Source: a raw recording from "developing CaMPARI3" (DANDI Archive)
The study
CaMPARI is a fluorescent calcium sensor that violet light converts permanently from green to red while calcium is high. Its fluorescence also dims reversibly on binding calcium, so its sign is opposite to GCaMP. The authors expressed CaMPARI1 and candidate variants in mice with viral vectors and compared them by two-photon imaging of living visual cortex.

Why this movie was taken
It is one of many recordings testing variants. Here CaMPARI1 variant 8 was delivered by retro-orbital PHP.N-capsid virus to mouse phpV8-5 (P60); imaging at 950 nm, 80 µm deep by the recording's name, during visual stimulation (type and timing not stored). Left: fluorescence; active neurons should darken. Right: same area, fall below each pixel's 85th percentile in noise units (1 black, 42 white), so a calcium rise should brighten. Motion, bleaching, stray light or vessel shadows can also show; faint flickering mottle is noise. 150 frames, 0.4 s apart, 0-59.6 s of excerpt time; each averages 12 raw frames, with 0.40 s smoothing. A 172x172 px crop enlarged 2-fold, placed using the authors' traces, not at random. No motion or bleaching correction stated; scale not recorded; orientation may be changed.

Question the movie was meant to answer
Does this variant's fluorescence change during visual stimulation, and if so where, when and for how long?

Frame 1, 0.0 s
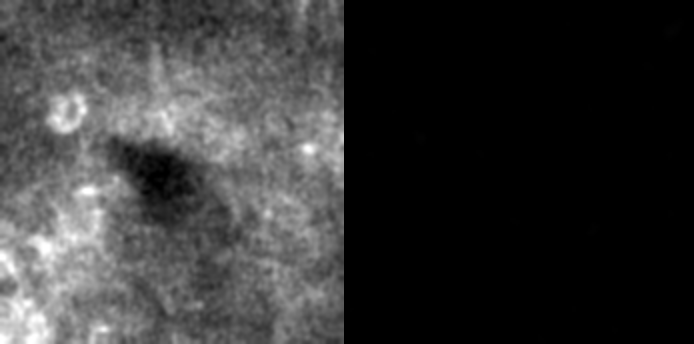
This is living mouse visual cortex about 80 µm down, a depth that in mouse usually lies in layer 1 or near its border with layer 2: mostly a felt of dendritic tufts and axons, with few cell bodies. Virus-delivered CaMPARI1 variant 8 fills the expressing cells. When a neuron fires, calcium enters through voltage-gated channels and, at active synapses, through receptors. Calcium binds the sensor's calmodulin domain and reversibly dims it, and pumps and exchangers then restore both calcium and brightness. Visual stimulation therefore tests whether driven cells and neuropil darken, and for how long.

One cell body shows sensor in a ring of cytoplasm around a dim centre, as expected if the sensor is kept out of the nucleus. Diffuse neuropil surrounds it, and bright puncta are probably processes in cross-section or small sensor accumulations. The dark wedge lacks sensor and is probably a blood vessel or the shadow of one above.

The tissue appears to be near its resting, low-calcium state: the drop map is almost black, so soma and neuropil alike sit close to their own upper brightness levels. Because that reference is relative, it cannot exclude steady baseline activity. No response is visible yet, and stimulus timing is unknown.

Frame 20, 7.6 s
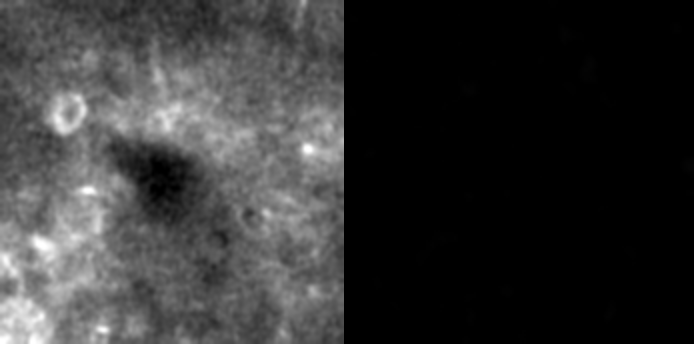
The cortex stays near its low-calcium state for these 7.6 s, with no sign of a synchronised visual response. The ring-shaped cell keeps its bright cytoplasm, the surrounding neuropil does not dim together, and the drop map stays almost black, its faint specks moving from place to place like noise. A strong burst in this cell should load its sensor with calcium and dim the whole ring; shared input to the tufts and axons should dim the neuropil broadly. Neither happens, so either no effective stimulus has arrived, these cells are not tuned to it, or their calcium rises are too small for this variant to report.

The ring's dim centre also persists, so the sensor remains largely excluded from the nucleus. Small dark profiles beside the wedge look somewhat clearer by the end, but the drop map does not mark them; a slight focus shift across unlabelled structures, perhaps capillaries, is likelier than local calcium entry.

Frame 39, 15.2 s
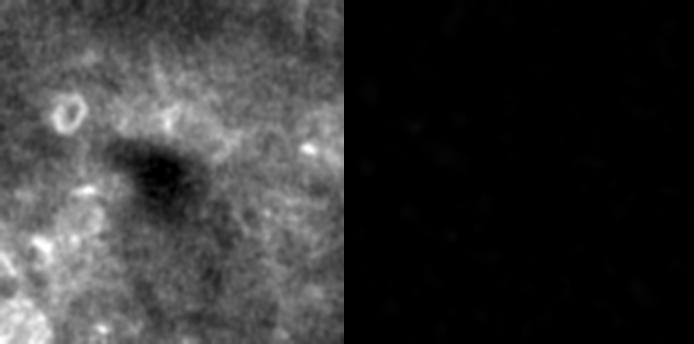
The cortex still shows no calcium response. The ring-shaped cell keeps its cytoplasm bright and its nucleus dim through to 15.2 s, and the neuropil shows no abrupt shared darkening. Cells and neuropil alike have faded by about 3% since the start; so slow and even a loss fits mild bleaching or a small focus drift better than synaptic drive. About 15 s without a local drop argues against strong, sustained drive to this patch, though brief or sparse firing could fall below what this variant reports.

What varies is which structures lie in the imaging plane. A thin process running from the ring cell, probably a neurite, shows between about 10 and 13 s and then fades. The small dark profiles beside the wedge blur and sharpen again, so their earlier clearing was not a trend. A rounded patch below the ring cell, possibly a second soma, is better outlined at 15.2 s. Such changes last seconds and come without sideways displacement, so they fit a slow drift in depth better than calcium entry; breathing and pulse are much quicker and would largely average out. The drop map's slightly stronger mottle at 15.2 s traces no cell, so it is probably the general fade plus noise.

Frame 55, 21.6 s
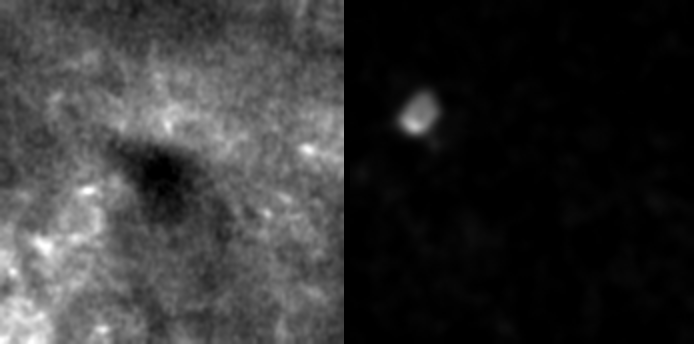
The ring-shaped cell now dims strongly, probably because calcium floods its cytoplasm during a burst or train of spikes and binds CaMPARI. The cell's light above the neuropil holds until about 18.4 s, is half gone by 19.6 s and over 90% gone by 21.6 s, as the drop map rises over the same cell. A build-up over about 3 s suggests repeated spikes adding calcium faster than pumps remove it, with slow sensor kinetics perhaps contributing. Purified CaMPARI1 changes brightness roughly six- to sevenfold between its calcium-free and calcium-bound states [PMC6202339], so a loss this complete would mean nearly saturated sensor, if this variant behaves alike. A sudden loss of the sensor's fluorescence would look the same until the cell recovers.

The drop also covers the nuclear region and runs in step with the ring, probably because out-of-focus cytoplasm adds light there, though some nuclear sensor could contribute. A faint spot just beneath the soma darkens with it and may be the start of a neurite.

Tissue movement is a poor explanation for the onset, since nearby puncta and the possible second soma persist as the ring dims. The neuropil shows only its slow general fade, so the response is cell-specific; a tuned visual response and spontaneous firing both remain possible.

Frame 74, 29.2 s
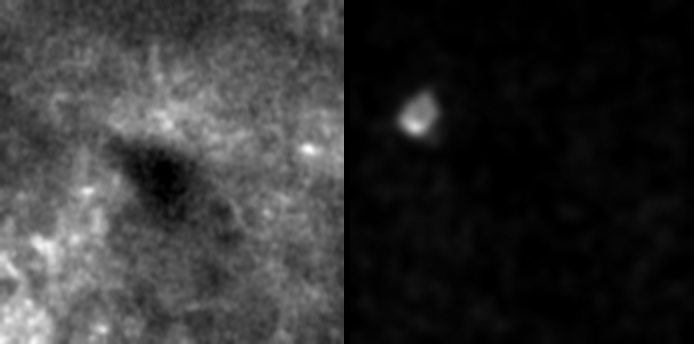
The ring-shaped cell stays dimmed instead of recovering. Its light above the neuropil is gone by about 22.4 s and stays gone; the drop signal strengthens slightly to about 25.6 s and eases a little by 28 s, a wobble of only a few per cent of the light lost. This rapid build-up and long plateau could reflect continued spiking, with calcium entry roughly balancing removal by pumps and exchangers and the sensor close to saturation. Purified CaMPARI1 releases calcium at 0.29 per second, a time constant near 3.4 s [PMC6202339], so release alone should begin to show within this interval unless variant 8 is much slower. Permanent photoconversion is less likely without known violet light, but only recovery would exclude it or another lasting loss.

The drop remains strongest along the soma's lower edge, probably because more sensor-filled cytoplasm lies there, not because calcium is higher. The faint spot beneath it stays darkened along with the soma, which fits the base of a neurite sharing the cell's change, though out-of-focus soma could contribute.

The possible second soma and the neuropil show no step of their own, only the slow fade shared by the whole field, about 7% since the start. The abrupt change therefore remains confined to one cell; without stimulus timing, a visual cause stays unproven.

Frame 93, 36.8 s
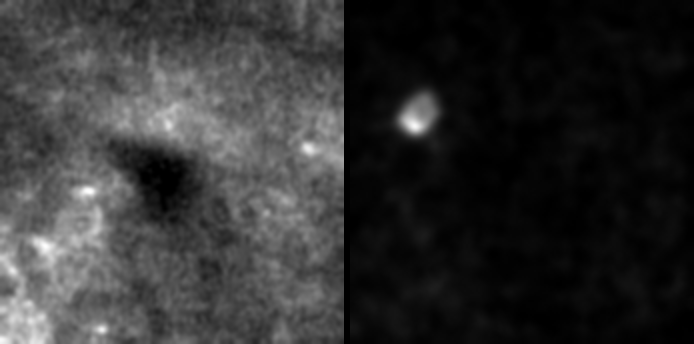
The ring-shaped cell remains dimmed, with no recovery about 15 s after the drop became strong. Its light above the neuropil stays within a few per cent of zero from 29.2 to 36.8 s, so the slight easing near 28 s did not become a decline. If spiking had stopped and the sensor were releasing calcium, the ring should return progressively, and 15 s is already over four times the release time constant of purified CaMPARI1 [PMC6202339]. A flat plateau needs either continued calcium entry that keeps the sensor nearly saturated, or a much slower variant. Calcium overload in a stressed cell, or a lasting loss of fluorescence, would look similar and becomes harder to dismiss the longer recovery is absent.

The possible second soma shows a clearer rounded rim at 32.8 and 36.8 s, strengthening its reading as a cell body. Its rim varies as if slight tissue movement shifts the focal plane, and it keeps its brightness relative to the neuropil. The neuropil has itself faded slowly, to about 8% below its starting level, but smoothly and together with cells and puncta. That fits bleaching or slow focus drift better than a shared stimulus response.

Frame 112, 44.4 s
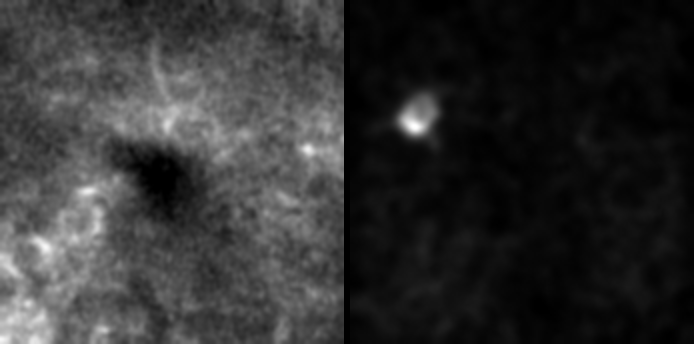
The ring-shaped cell stays dimmed, with no recovery about 23 s after the drop became strong. Its light above the neuropil does not return between 36.8 and 44.4 s, and the small rise in its drop signal follows the fading field. Ongoing spiking with near-saturated sensor could hold it there, but so flat a plateau fits poorly with separate stimulus presentations unless this variant releases calcium many times more slowly than purified CaMPARI1. Sustained calcium overload or lasting loss of fluorescence therefore remains a serious alternative.

Slight tissue movement still shifts the focal plane. A thin process above the vessel-like wedge and the small unlabelled profiles beside it sharpen and fade, and the possible second soma's rim varies. These structures return while the ring does not, so simple defocus is an unlikely cause. At 44.4 s the drop is a little more rim-like, probably from the same focal shift; the spot beneath the soma is still darkened, as it has been since the cell dimmed.

The second soma and the neuropil show no local drop. They share the slow fade of the whole field, now about 10% since the start, so the abrupt change remains confined to one cell.

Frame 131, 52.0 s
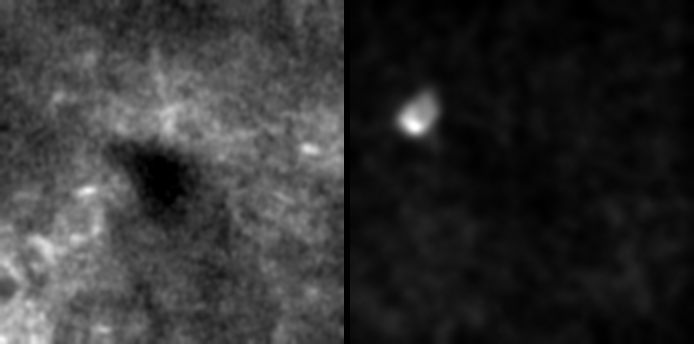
The ring-shaped cell remains dimmed, with no sign of whole-cell recovery about 30 s after the drop became strong. Its cytoplasmic ring does not return from 44.4 to 52.0 s. Its drop signal creeps up by about a tenth, but the neuropil around it fades by a similar amount of light, so the cell itself has hardly changed. If calcium is still high, entry must be matching removal while the sensor sits close to saturation. A single brief response that had ended long ago would require this variant to release calcium about ten times more slowly than purified CaMPARI1 does [PMC6202339]. Calcium overload or lasting loss of fluorescence remains possible, and the movie cannot separate these.

A small punctum at the cell's former upper rim, faintly visible ever since the ring dimmed, brightens at about 50-52 s. It could be a scrap of cytoplasm, but a neighbouring process moving further into focus is likelier, because the rest of the ring stays dim and other fine structures also sharpen and fade.

The second soma and the neuropil show no abrupt drop, only the continuing slow fade, so no shared visual response appears here.

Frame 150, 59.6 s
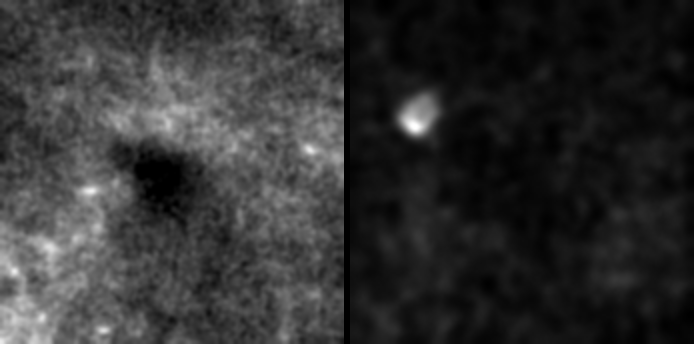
The ring-shaped cell ends the excerpt still dimmed, about 38 s after its drop became strong, and none of its ring has returned. Its drop signal is slightly higher at the end only because the whole field keeps fading. The small punctum at its former upper rim drops back to the faint level it held earlier, so it was probably a neighbouring process varying in focus, not the start of recovery.

The variant therefore reports one large, cell-confined dimming that begins at about 18.4-18.8 s, is complete by about 22.4 s and outlasts the excerpt. The onset fits calcium entry during spiking. The plateau is less certain: continued firing with near-saturated sensor, very slow calcium release, calcium overload and lasting fluorescence loss all remain possible.

Cells, puncta and neuropil have also faded together, to about 13% below the start, a little more in the patch holding the second soma, whose outline weakens at 59.6 s. The fade runs smoothly through the whole minute and is what spreads mottle over the drop map. Bleaching or slow focus drift is likelier than shared calcium entry. No time-locked response to visual stimulation is visible, and a visual cause for this cell's event remains unproven.

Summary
In this patch of living visual cortex, CaMPARI1 variant 8 fills cell bodies and neuropil. Spiking admits calcium, which binds the sensor and dims it; clearance by pumps and exchangers should restore brightness. Until about 18.4 s one cell showed bright cytoplasm around a sensor-poor nucleus. Its light above the neuropil was then half lost by 19.6 s and gone by 22.4 s, in ring and nuclear region together, and a spot at the soma's base, perhaps a neurite, darkened with it. None of the ring returned by 59.6 s. Repeated spiking probably caused the onset. The plateau could reflect continued firing with near-saturated sensor, slow calcium release, calcium overload or lasting fluorescence loss. Nearby puncta and a possible second soma showed no matching step. The whole field faded smoothly by about 13% over the minute, which fits bleaching or slow focus drift better than a shared response, and makes the drop signal creep upward late on. Slight shifts in focal depth brought fine processes in and out of view, with almost no sideways movement.

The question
The movie answers this partly. The fluorescence does change during the recording: one cell is bright at 0 and 15.2 s, dims from about 18.4-18.8 s, and is still dim at 29.2, 44.4 and 59.6 s. The event therefore lasts at least 38 s, and its end is not captured. The neuropil and the possible second soma show only the slow general fade, although small or brief signals could be missed. The direction and cell-shaped extent of the drop fit a calcium rise, but without recovery that remains likely, not proven. Stimulus timing is unknown, there is only one event, and the excerpt was chosen for its clearest dip, so a visual cause cannot be established.

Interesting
1. The cell dims within about 4 s but does not recover in about 38 s. Purified CaMPARI1 releases calcium with a time constant near 3.4 s [PMC6202339], so slow release would need a variant about ten times slower. In another recording from this mouse (110 µm deep) a second cell also dims over about 6 s and stays dim for over 30 s while the field fades, whereas a cell carrying this variant in a different mouse dips partly and recovers within about 4 s. That makes very slow release less likely, and points to sustained high calcium or a lasting loss in this animal; this is an inference from three cells. Record for minutes alongside electrophysiology or a spectrally separate calcium sensor, vary the laser power, and check the red form for photoconversion.

2. The dimmed cell vanishes into the neuropil. Other faint cells might therefore already be high in calcium, and choosing bright cells could favour quiet ones. The vanishing is clear; the bias is a guess. A co-expressed calcium-insensitive nuclear marker would reveal hidden cells.

3. One soma responds without its neighbours or the neuropil. If the depth is truly layer 1, the cell may be an interneuron with its own input, but uneven expression or ill health could also explain it. Confidence in its identity is low. Repeat timed stimuli, then identify the cell by interneuron markers and check its health in fixed tissue.

